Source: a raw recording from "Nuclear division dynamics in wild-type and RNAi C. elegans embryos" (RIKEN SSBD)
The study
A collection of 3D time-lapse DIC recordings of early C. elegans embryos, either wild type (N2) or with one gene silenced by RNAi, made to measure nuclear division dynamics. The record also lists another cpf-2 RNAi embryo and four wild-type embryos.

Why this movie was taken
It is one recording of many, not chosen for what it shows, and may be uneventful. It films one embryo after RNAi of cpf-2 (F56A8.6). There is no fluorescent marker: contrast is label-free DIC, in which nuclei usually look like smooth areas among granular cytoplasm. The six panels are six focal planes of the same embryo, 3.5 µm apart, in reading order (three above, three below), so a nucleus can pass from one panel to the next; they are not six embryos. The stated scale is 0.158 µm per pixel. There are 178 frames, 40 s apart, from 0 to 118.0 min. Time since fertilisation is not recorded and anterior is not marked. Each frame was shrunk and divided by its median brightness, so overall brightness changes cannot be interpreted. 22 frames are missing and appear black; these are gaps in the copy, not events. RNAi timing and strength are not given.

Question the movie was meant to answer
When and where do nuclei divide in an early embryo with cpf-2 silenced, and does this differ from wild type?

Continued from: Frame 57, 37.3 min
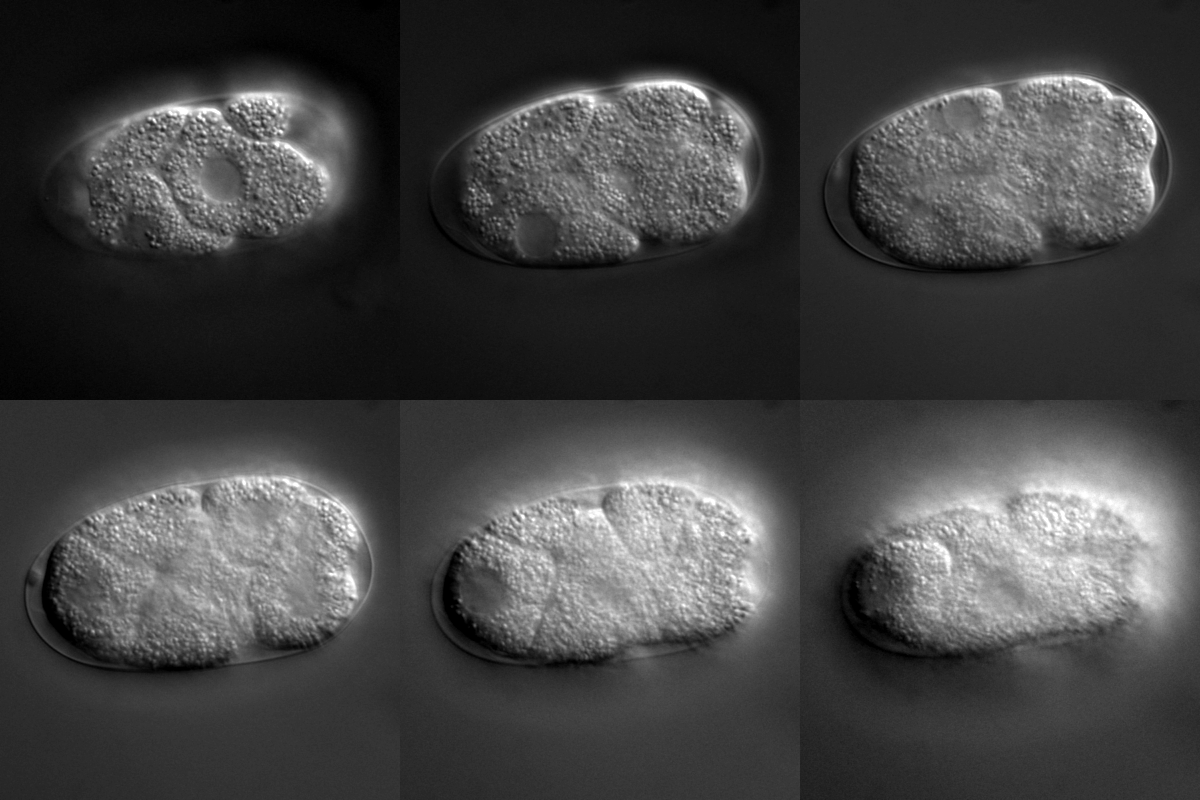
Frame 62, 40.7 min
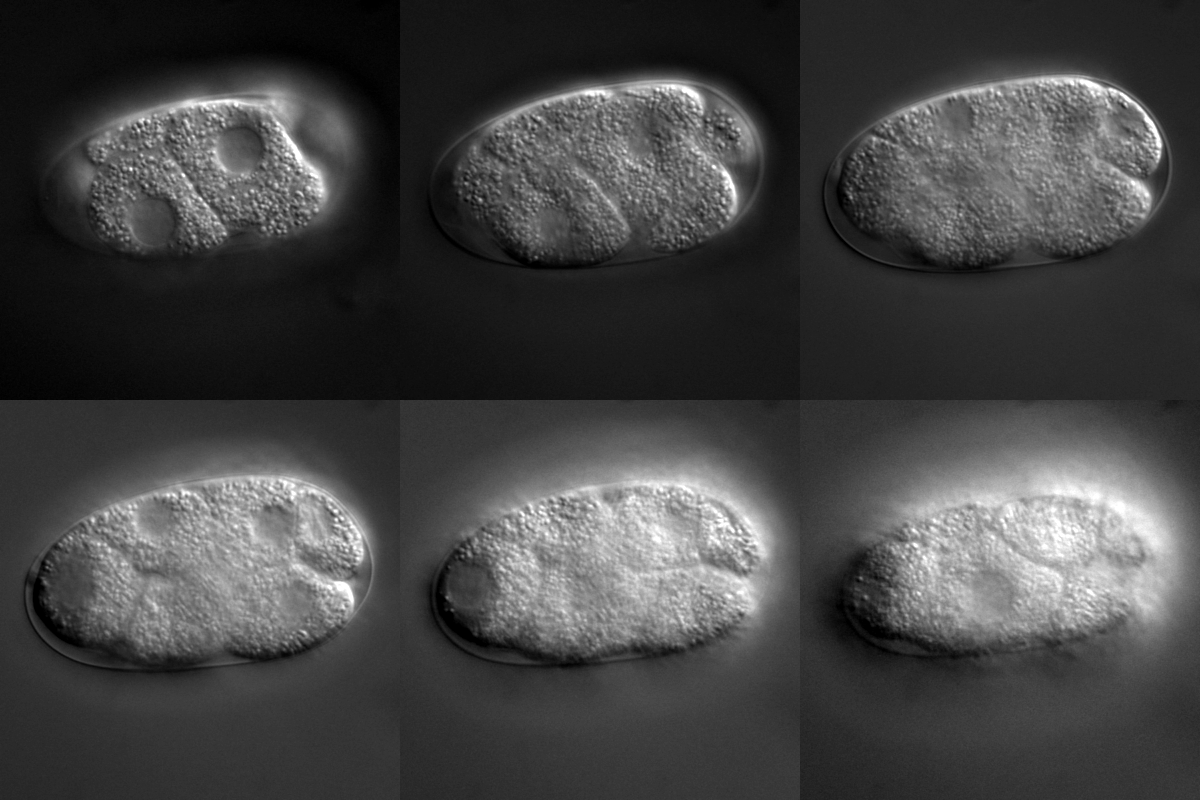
P2 has finished cleaving, bringing the embryo to the eight-cell stage. The posterior indentation deepened into a cleft between 37.3 and 38.7 min, and by 40.7 min a small ventral cell and a larger dorsal cell lie across it, each with a re-forming nucleus. These are most likely P3 and C, because in this embryo ABp marks dorsal and EMS ventral. The nucleus just anterior to P3, on the same side of the cleft, belongs to E, with MS ahead of it across EMS's closed furrow. With the four AB granddaughters this gives about eight nuclei across the planes, so every four-cell blastomere has divided.

The cells are also shifting together. The shallow ABp daughter's nucleus moved ventrally, the shallow ABa daughter's nucleus rose to the shallowest plane, and MS's sank deeper. This probably reflects the embryo rolling about its long axis inside the eggshell, its ventral side turning away from the shallow face, perhaps with local cell rearrangement. No division failure from cpf-2 RNAi is evident.

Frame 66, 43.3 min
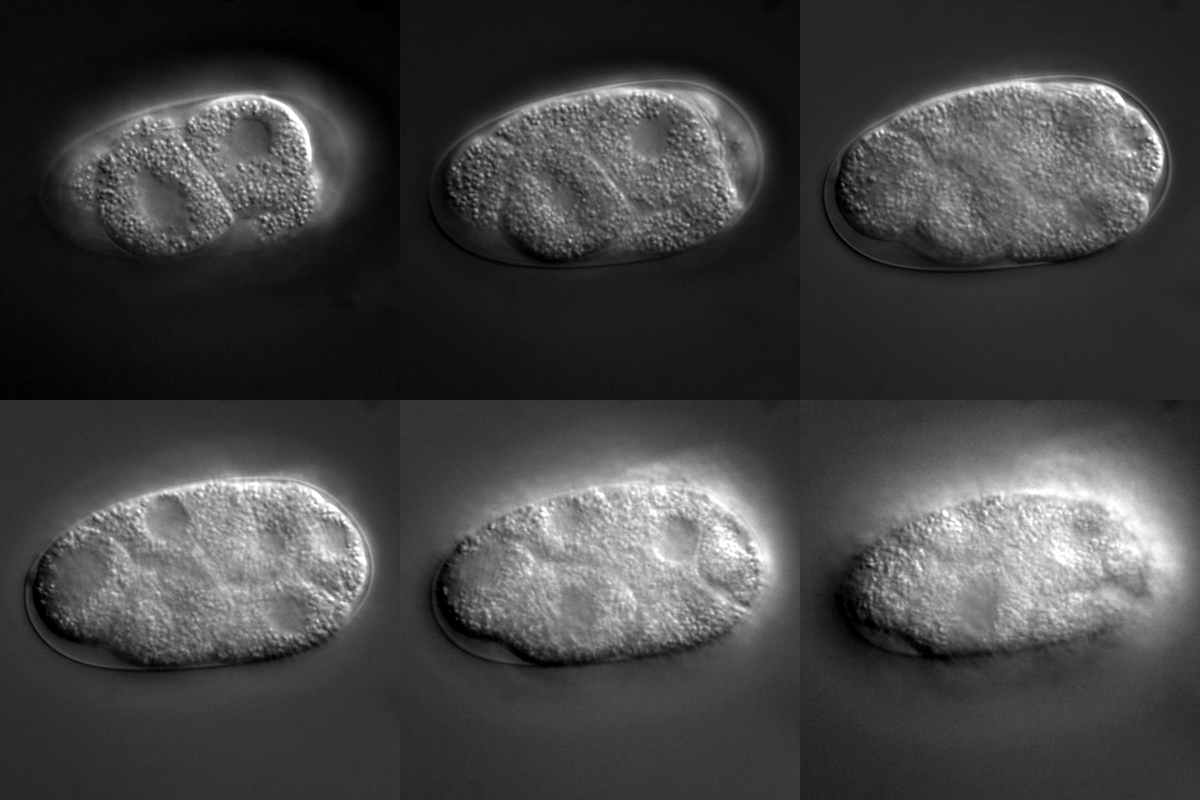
The anterior AB descendants are entering their next mitosis, while the posterior cells are in interphase. The shallow ABa daughter has swollen and rounded, and its nucleus, crisply circular at 40.7 min, has become a larger oval clearing with a soft edge by 43.3 min. This probably marks envelope breakdown, about 14 min after the previous one. Its deep sister's nucleus is also more diffuse, though defocus could contribute. Notches beside these cells suggest cortical tension is rising before division.

The roll continues: the ventral cells MS and E carry their nuclei deeper, while the deep ABp daughter's nucleus rises.

At the posterior, the cleft between P3 and C closes from the outside as the two flatten together, probably through adhesion. P3 is the small, clearly bounded cell at the posterior tip, with E ventral-anterior to it and C on the dorsal side. Its small size is expected, because P2 divides unequally and leaves the germline precursor less cytoplasm. These posterior nuclei remain intact, so AB descendants still lead, and no cpf-2 defect is obvious.

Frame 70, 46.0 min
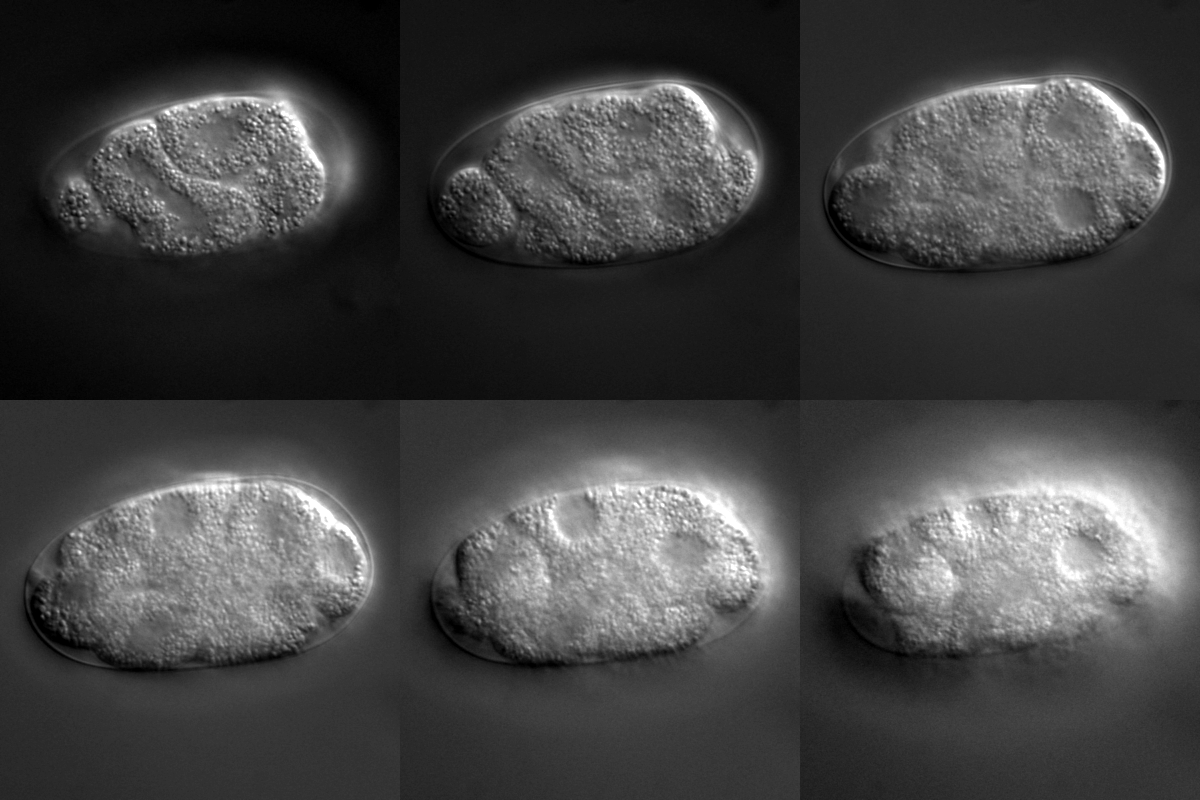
The AB descendants are now dividing, while the posterior cells remain in interphase. In the shallow ABa daughter, the clearing left by envelope breakdown stretched by 45.3 min into a long band running obliquely from ventral-anterior to dorsal-posterior, and by 46.0 min the cell had lengthened with it. This fits anaphase, with microtubules excluding yolk granules as the spindle elongates; cleavage is not complete. Its ventral neighbour, the shallow ABp daughter, follows: its nucleus lost its sharp edge after about 44.0 min and is now a diffuse clearing, slightly elongated lengthwise.

A rounded cell has bulged into the anterior gap in the shallow planes, above a large, bounded clear area in the deep ones. They are probably the daughters of the deep ABa daughter, dividing along the optical axis.

C's nucleus, dorsal and posterior, rose toward the shallow planes while the nuclei of MS and E, ventral, sank, so the roll continues. These three nuclei and P3's keep clear outlines, preserving the lineage lag, with no obvious cpf-2 defect.

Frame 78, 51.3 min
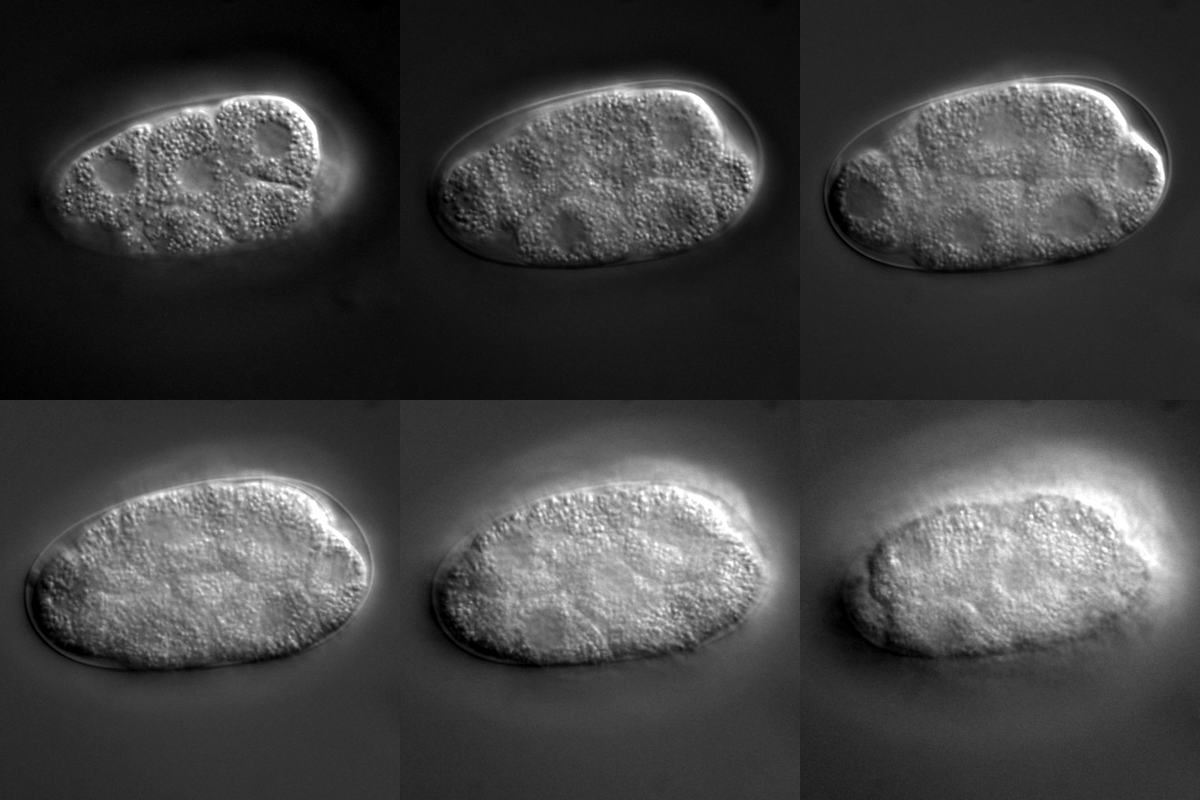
The AB descendants have completed another cleavage and are rebuilding their nuclei, and mitosis has passed to the daughters of EMS. The shallow anterior cell furrowed by 46.7 min across its earlier elongated clearing, confirming anaphase, and by 48.0 min had left two daughters. Its ventral neighbour then divided lengthwise, with a new boundary between its daughters at 48.0 min. By 51.3 min, three shallow cells have round, outlined nuclei, consistent with renewed nuclear import and growth. The anterior cell has flattened against its neighbours, probably as mitotic tension falls and adhesion spreads the contacts.

MS and E now follow, about 4-5 min behind AB. E's nucleus, the large deep one on the ventral-posterior side, stayed clear until about 50 min and is a faint, lengthened clearing by 51.3 min, consistent with envelope breakdown and spindle elongation. Just anterior to it a long clear band at mid-depth marks MS in anaphase. The nuclei of C and P3 remain intact. This AB, then MS and E, then C and P3 order is the wild-type one, so no cpf-2 defect is obvious.

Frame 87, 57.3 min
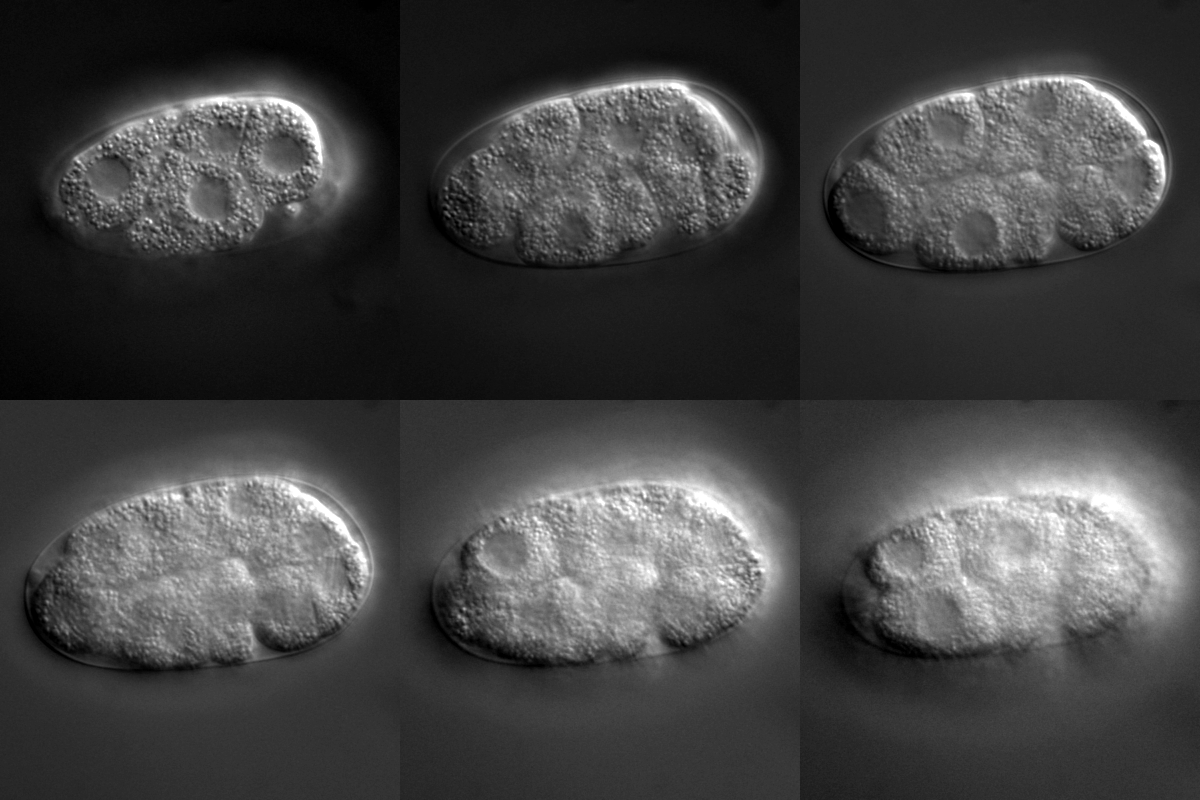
The EMS daughters finish cleaving and C begins, so division passes in order from AB to MS and E and then to C. The ventral surface indented at 52.0 min, and by 52.7-54.7 min clefts crossed several planes there. The anterior one divides the MS region from E; the second separates E's daughters, Ea and Ep. Nuclei re-form in MS's two daughters by 52-53 min and in Ea by 54-55 min. These cells follow the leading AB descendants by about 5 min, as in wild type.

C's nucleus, dorsal and posterior, became a large, soft-edged clearing by 54.7 min, after probable envelope breakdown, and stretched lengthwise by 56.0 min. By 57.3 min a dorsal furrow cuts deep between its daughters, about 20 min after P2 began cleaving; closure is unconfirmed.

P3's nucleus at the posterior tip remains intact, as expected of the slowest lineage. Among shallow AB descendants, nuclei enlarge in interphase. The MS and E daughters' nuclei rise while C's sinks, so the earlier roll is partly reversing. No obvious cpf-2 defect appears.

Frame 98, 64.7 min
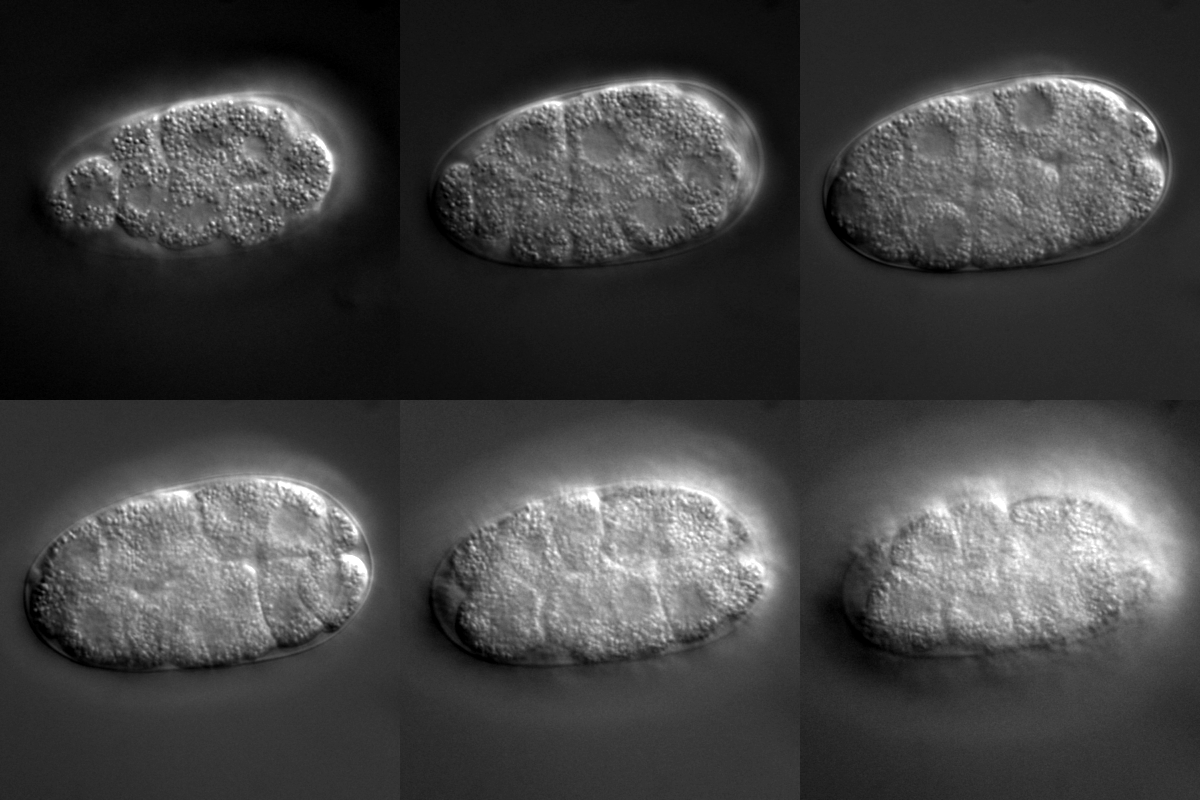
The AB descendants are passing through another nearly synchronous mitosis, which takes the embryo to roughly 24 cells if every AB cell completes it. The deep anterior nuclei swelled at 58.7 min, softened by 60.0 min and were lost by 62.0 min, consistent with envelope breakdown. The shallow central and dorsal nuclei followed, spreading into diffuse clearings at 62.0 min. By 64.7 min new boundaries cross the deep planes, a small cell bulges anteriorly, and a small cell on the dorsal edge holds a re-forming nucleus. Cleavage has therefore finished in at least some cells, about 16-17 min after the previous AB round; wild-type AB cycles are similarly short.

The MS daughters, shallow on the ventral side, keep outlined nuclei, as do the E daughters behind them, so lineages stay on separate timers. C's furrow has closed into a straight border between its two daughters. At the posterior tip, P3's nucleus became a soft clearing by 62.0 min, and by 64.7 min a notch separates two small cells, probably D and P4. No cpf-2 defect is obvious.

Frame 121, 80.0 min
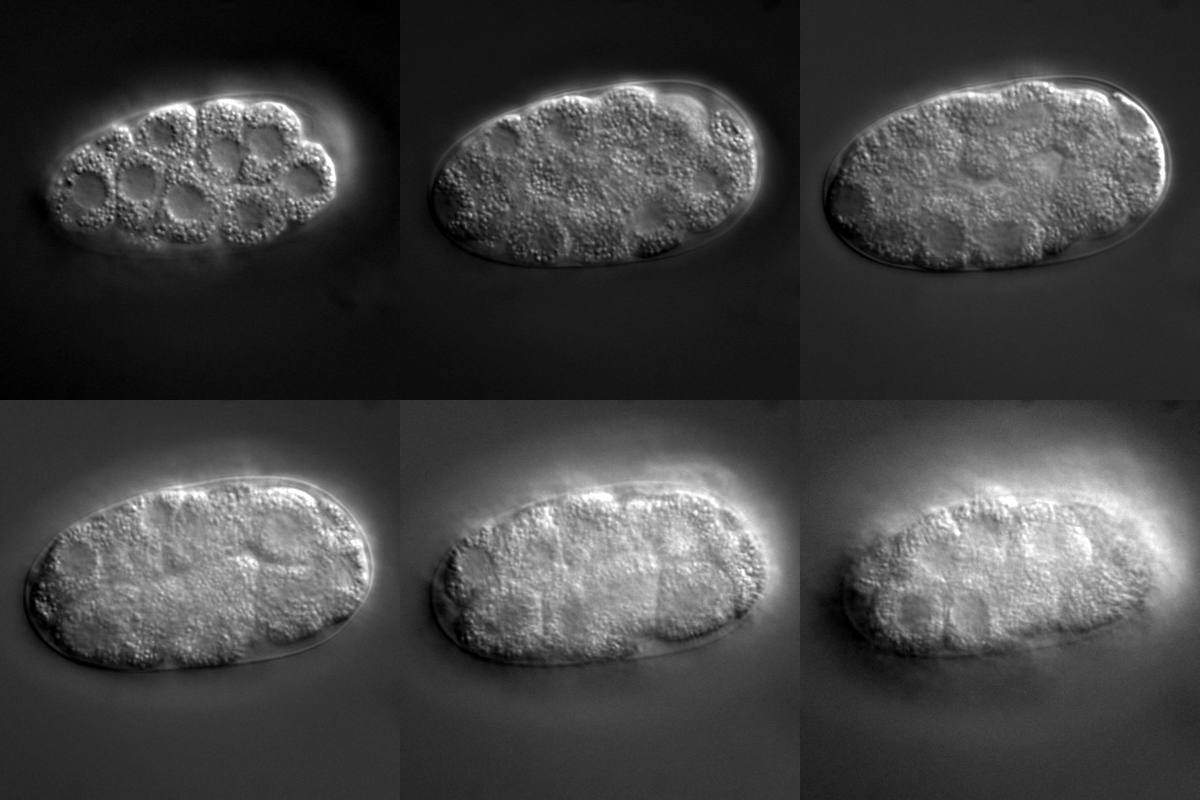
The AB descendants have finished their cleavage round and returned to interphase, while the MS, C and E daughters take their turn. AB nuclei were re-forming at 67.3 min and round by 74.7 min. By 80.0 min the shallowest plane holds about eight outlined nuclei, so another AB round has not visibly begun; in wild type, cycles lengthen here.

The MS daughters lost their nuclear outlines at about 71-74 min and smaller nuclei re-formed by about 76 min. That is roughly 21 min after their birth, close to the 22-24 min reported in wild type (PMC4152275). The C daughter nucleus, conspicuous and dorsal-posterior at 77.3 min, lost its edge by 80.0 min.

The probable E daughters, at the ventral-posterior side, stayed outlined for about 25 min, but Ea's nucleus is softening at 80.0 min, which suggests it too is nearing mitosis. In wild type, Ea and Ep start ingressing at the 26-cell stage and take 40-42 min to divide (PMC4152275). Here their nuclei shifted less than about 3 µm between 65 and 79 min, so no ingression is evident. No obvious division failure appears.

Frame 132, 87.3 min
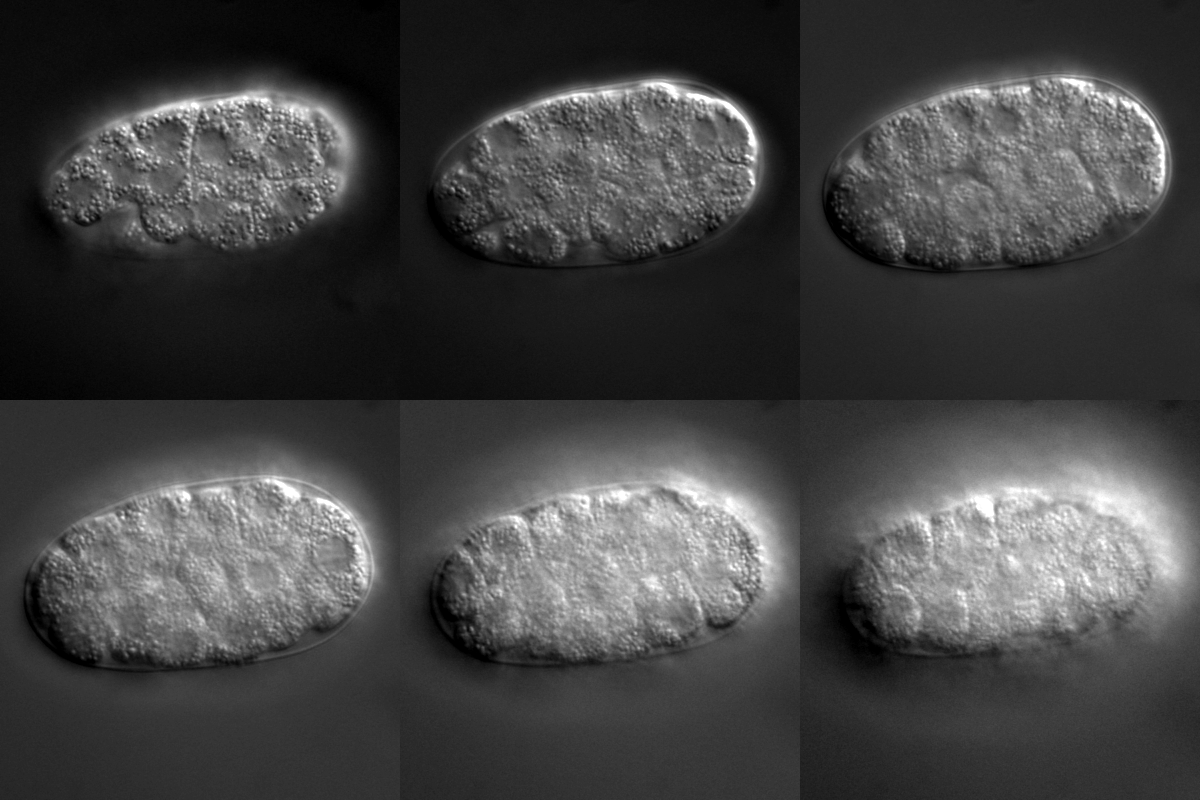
The probable E daughters have divided, just ahead of the AB round that followed. Their nuclei lost contrast between 80.0 and 82 min. Ea then rounded up and bulged at the ventral-posterior surface at 81.3-82.7 min, before being covered by neighbours. Smaller nuclei occupy their places by 85-87 min, so they cleaved about 30 min after E did. In wild type this cycle lasts 40-42 min, against 22-24 min for the MS daughters, and mutants that fail to make gut divide these cells early without starting gastrulation (PMC4152275). The early, exposed division is therefore a possible effect of cpf-2 RNAi, if I have followed the right cells.

The posterior C daughter had split into two bordered cells by 81.3-82.0 min. Among AB descendants, the deep anterior pair lost their outlines by 82.7 min. The shallow central nuclei drew out into long clearings by 84.0-84.7 min, and new borders cross the tissue by 87.3 min. This comes 20-22 min after the previous round, which fits the cycle lengthening known in wild type. A notch has opened at the anterior-dorsal edge, probably from division shape changes. No arrest is evident.

